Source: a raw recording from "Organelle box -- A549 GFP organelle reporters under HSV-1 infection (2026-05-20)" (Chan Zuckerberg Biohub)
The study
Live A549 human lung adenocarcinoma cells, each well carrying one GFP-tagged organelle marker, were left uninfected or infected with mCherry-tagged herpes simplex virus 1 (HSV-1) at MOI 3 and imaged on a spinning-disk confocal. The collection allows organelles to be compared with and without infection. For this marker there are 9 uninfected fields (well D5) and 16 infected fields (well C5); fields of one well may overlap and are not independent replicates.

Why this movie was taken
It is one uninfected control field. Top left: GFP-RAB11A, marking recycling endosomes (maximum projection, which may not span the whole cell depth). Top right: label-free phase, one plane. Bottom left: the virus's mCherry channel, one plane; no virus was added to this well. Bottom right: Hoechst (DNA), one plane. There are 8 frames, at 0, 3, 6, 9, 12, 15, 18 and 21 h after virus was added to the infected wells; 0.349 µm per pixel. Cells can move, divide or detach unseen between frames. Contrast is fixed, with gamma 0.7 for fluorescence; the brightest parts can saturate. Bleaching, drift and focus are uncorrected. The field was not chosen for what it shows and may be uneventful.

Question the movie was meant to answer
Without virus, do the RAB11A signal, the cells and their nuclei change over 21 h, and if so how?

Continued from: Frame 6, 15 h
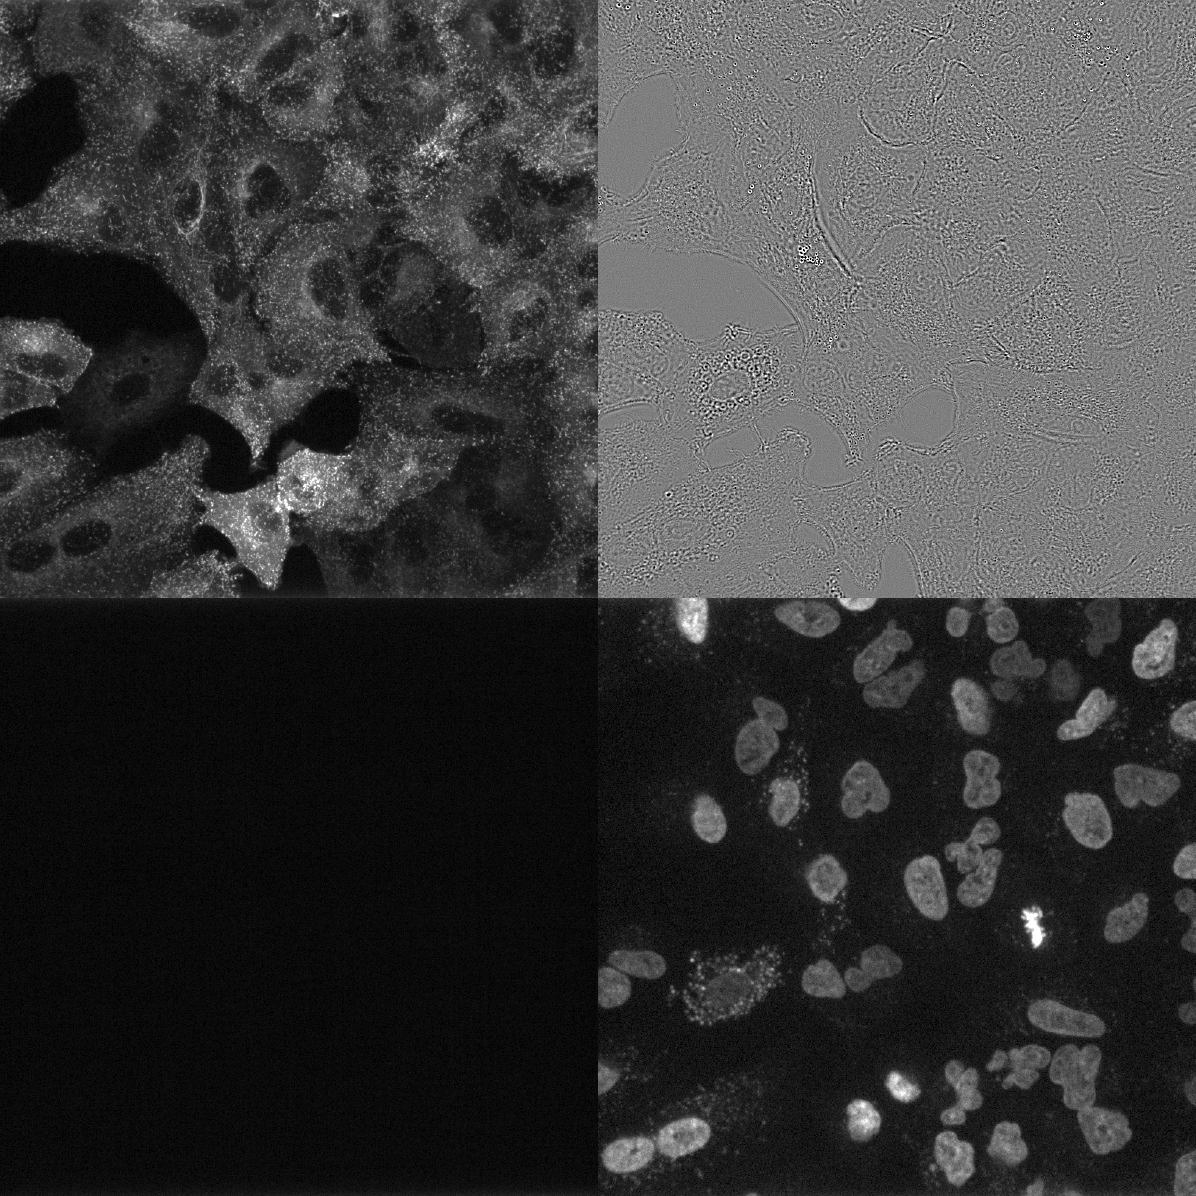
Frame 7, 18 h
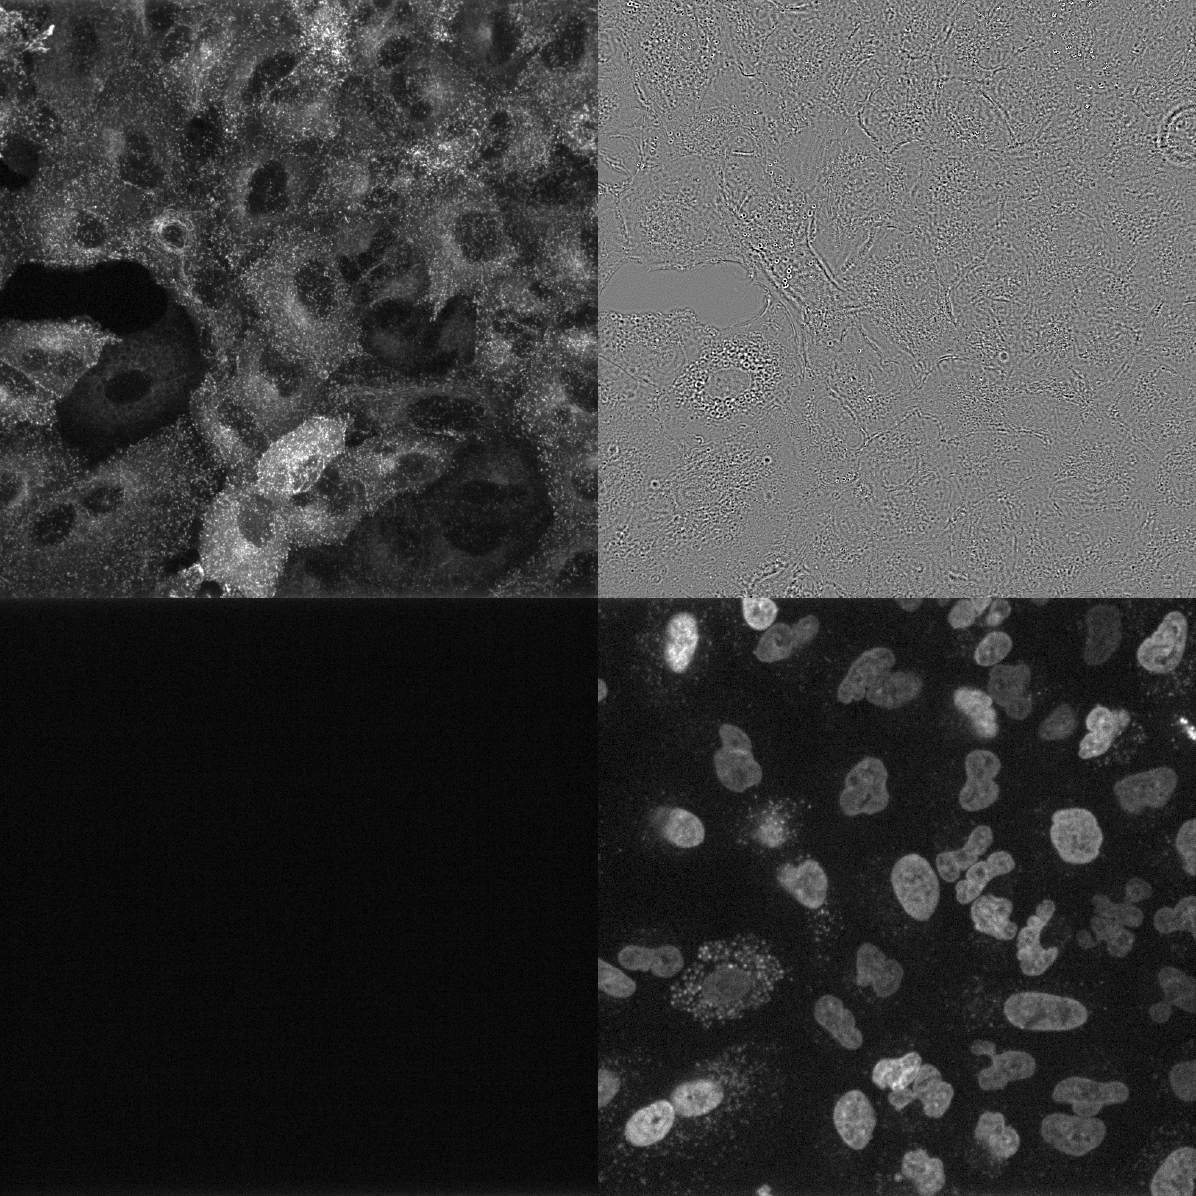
The sheet is closing its openings as newly divided cells respread. The two RAB11A-bright daughters have flattened into broad, adjoining cells, and the gaps around them are almost gone; the upper opening is a remnant and the main one has shrunk, leaving only a few per cent of the field open. The granular cell now borders the sheet along its lower side. RAB11A no longer crowds around one bright daughter's nucleus but spreads as puncta through the cell, consistent with endosomes dispersing after mitosis, or with flattening. Both nuclei have enlarged and dimmed as chromatin decondenses, one smooth, one lobed.

The 15 h metaphase plate has probably given the lobed and C-shaped nuclei now side by side among RAB11A-dim cells, again linking division with irregular nuclei. The two lobed bodies beside them have separated, with a RAB11A-positive line between them, which strengthens the reading that their parent also divided. Nearby, a compact interphase nucleus has given way to a dim, multilobed cluster of about twice its area but similar total Hoechst signal, probably two overlapping daughters. At the far edge, another cell, partly out of view, has condensed chromosomes, so cycling continues.

One speck-surrounded nucleus has become hazy within a compact RAB11A ring; its narrow cell has probably been squeezed upward out of the Hoechst plane, though early death is possible. mCherry stays dark.

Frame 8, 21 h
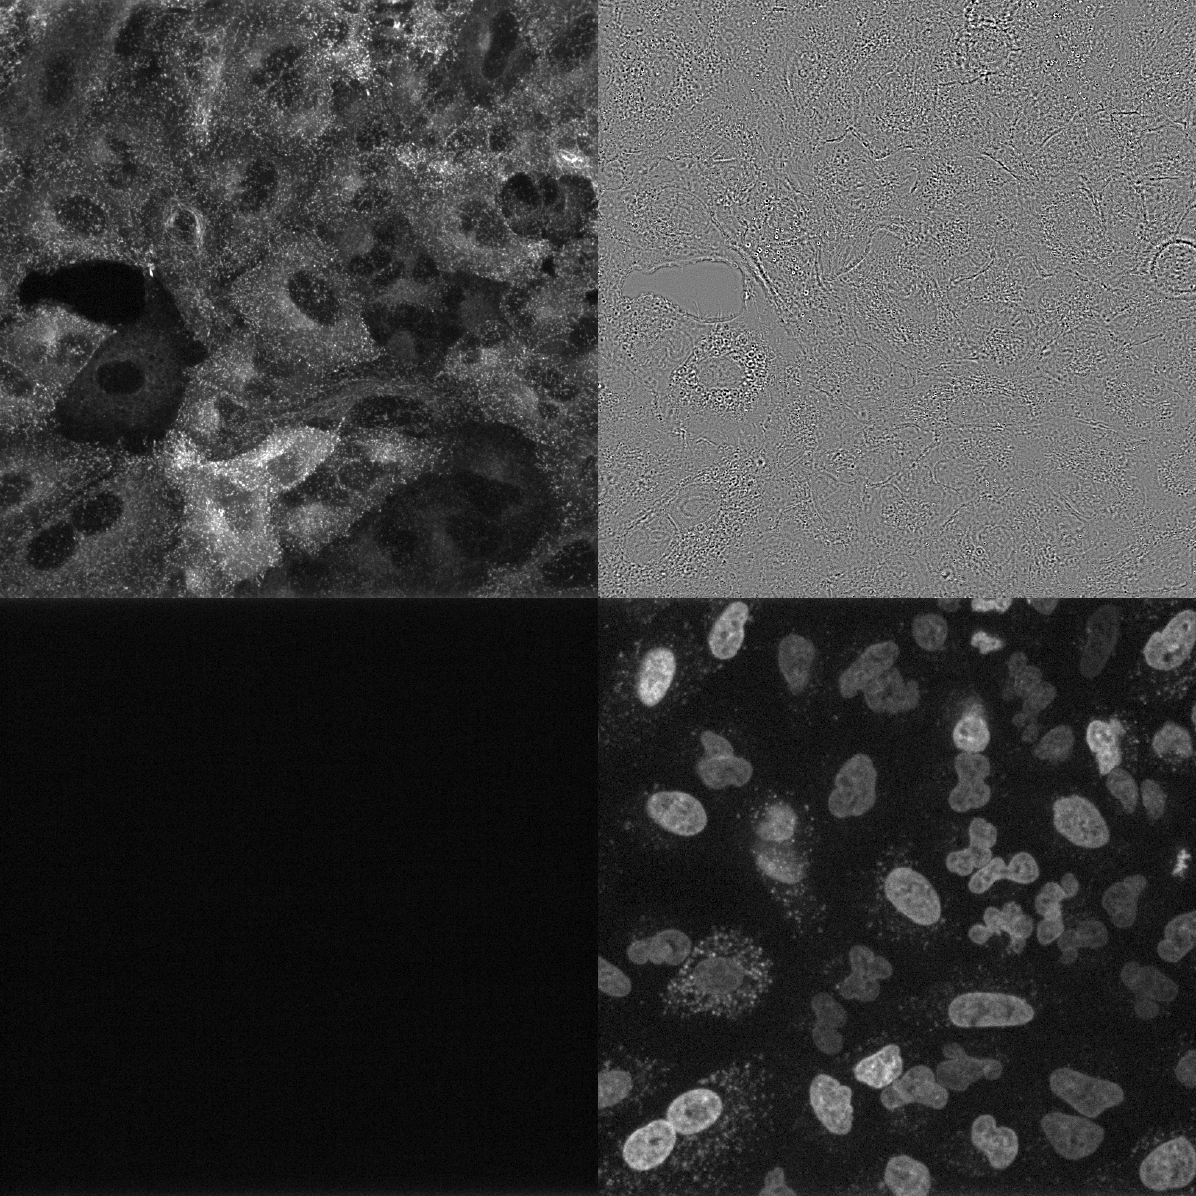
The sheet has nearly sealed and is still cycling at 21 h. The upper opening has closed and the main one is smaller. The upper RAB11A-bright daughter has stretched into a tapering arm along its sister, and a broad, RAB11A-rich extension from the pair, whose cell of origin is unclear, now reaches the granular cell. This extension is about as bright as the densest part of the lower daughter, and overlap of the two cells adds to a projected signal, so it is only weak evidence for directed recycling.

At the far edge, one RAB11A-dim cell has probably divided: two small nuclei replace its larger interphase one. Below, another cell has condensed chromosomes where an interphase nucleus lay; it is probably not the cell seen in mitosis at 18 h. Two compact chromatin masses at the top edge suggest anaphase or telophase, though one is cut off.

Several nuclei have become more deeply lobed without dividing, so reshaping in interphase probably adds to this irregularity. The hazy, speck-surrounded nucleus is clearer and its RAB11A ring has elongated, making early death less likely; its neighbour is now hazy, probably from crowding or focus.

RAB11A remains as punctate as at 0 h without a lasting field-wide rearrangement, and mCherry stays dark. Without virus, endosome distribution therefore varies locally with cell shape and division.

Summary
RAB11A marks the recycling endosomes that return internalised membrane and receptors to the surface. In these uninfected A549 cells it stayed mainly punctate over a diffuse pool throughout, while the sheet around it grew and closed its openings, from about a third of the field at 0 h to about 3% at 21 h. Edge cells advanced in bouts. The brightest cell had a RAB11A-dense tip at 0 and 3 h, but the enrichment faded at 6 h and was gone at 9 and 12 h, although the front advanced again. Division interrupted its advance by 15 h; its daughters respread, and by 21 h one small opening remained. Dividing or newly divided cells appeared throughout. A prophase cell at 9 h had a RAB11A focus beside its nucleus; by 12 h its probable daughters had scattered puncta, consistent with endosomes gathering at the centrosome and dispersing after mitosis. Many nuclei were lobed, some after division and others by reshaping in interphase.

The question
Partly answered. The cells clearly changed: they spread, divided and nearly closed the openings (compare 0, 12 and 21 h), and nuclei in the field rose from roughly 34 to 55, through division plus possible entry from outside. Nuclei condensed in mitosis and changed shape, with many dim, multilobed ones by 21 h. RAB11A changed locally at fronts and around division (6, 9, 12 and 15 h), without a lasting field-wide rearrangement: its mean signal per cell-covered area fell about 12% by 3 h, then stayed nearly level, and its graininess varied by only about 5%, whereas the same measure rose by nearly half in one infected field. mCherry stayed dark, and no cell clearly died. Two other fields of this well closed in the same way, but they are not independent replicates. Three-hour gaps make lineages probable, and thickness, focus and bleaching limit intensity claims.

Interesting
1. Lobed nuclei often followed division, notably 9 to 12 h and 15 to 18 h, and some persisted. Chromosome segregation or envelope reassembly may be faulty, perhaps worsened by Hoechst and light. Two touching nuclei near the lower edge (12 to 21 h) could share one cell. Moderately sure for lobing, unsure for binucleation. Test: image lamin, chromosomes and membrane every few minutes, with and without Hoechst.

2. RAB11A enrichment and advance came apart: the brightest cell's tip was dense while narrow (3 h), but its broad front advanced without enrichment (9 to 12 h). Enrichment may belong to narrow, thick tips, or recycling may supply only some kinds of protrusion. In A549 cells, the recycling effector RCP promotes migration (PMC5739595), so a role remains plausible. Sure of the pattern in this one cell, unsure of its cause. Test: take z-stacks with a volume marker, then acutely inhibit RAB11A and measure protrusion.

3. The RAB11A-dim granular cell kept Hoechst-positive specks for 21 h, without visible division, spread several-fold and joined the sheet. Fewer specks surrounded other nuclei, including two inside the sheet from 0 h. They could be dye in lysosomes or lamellar-body-like organelles, more abundant in a slow-cycling or senescent cell. Sure it persisted, unsure of its state. Test: LysoTracker, ABCA3, senescence and proliferation markers.

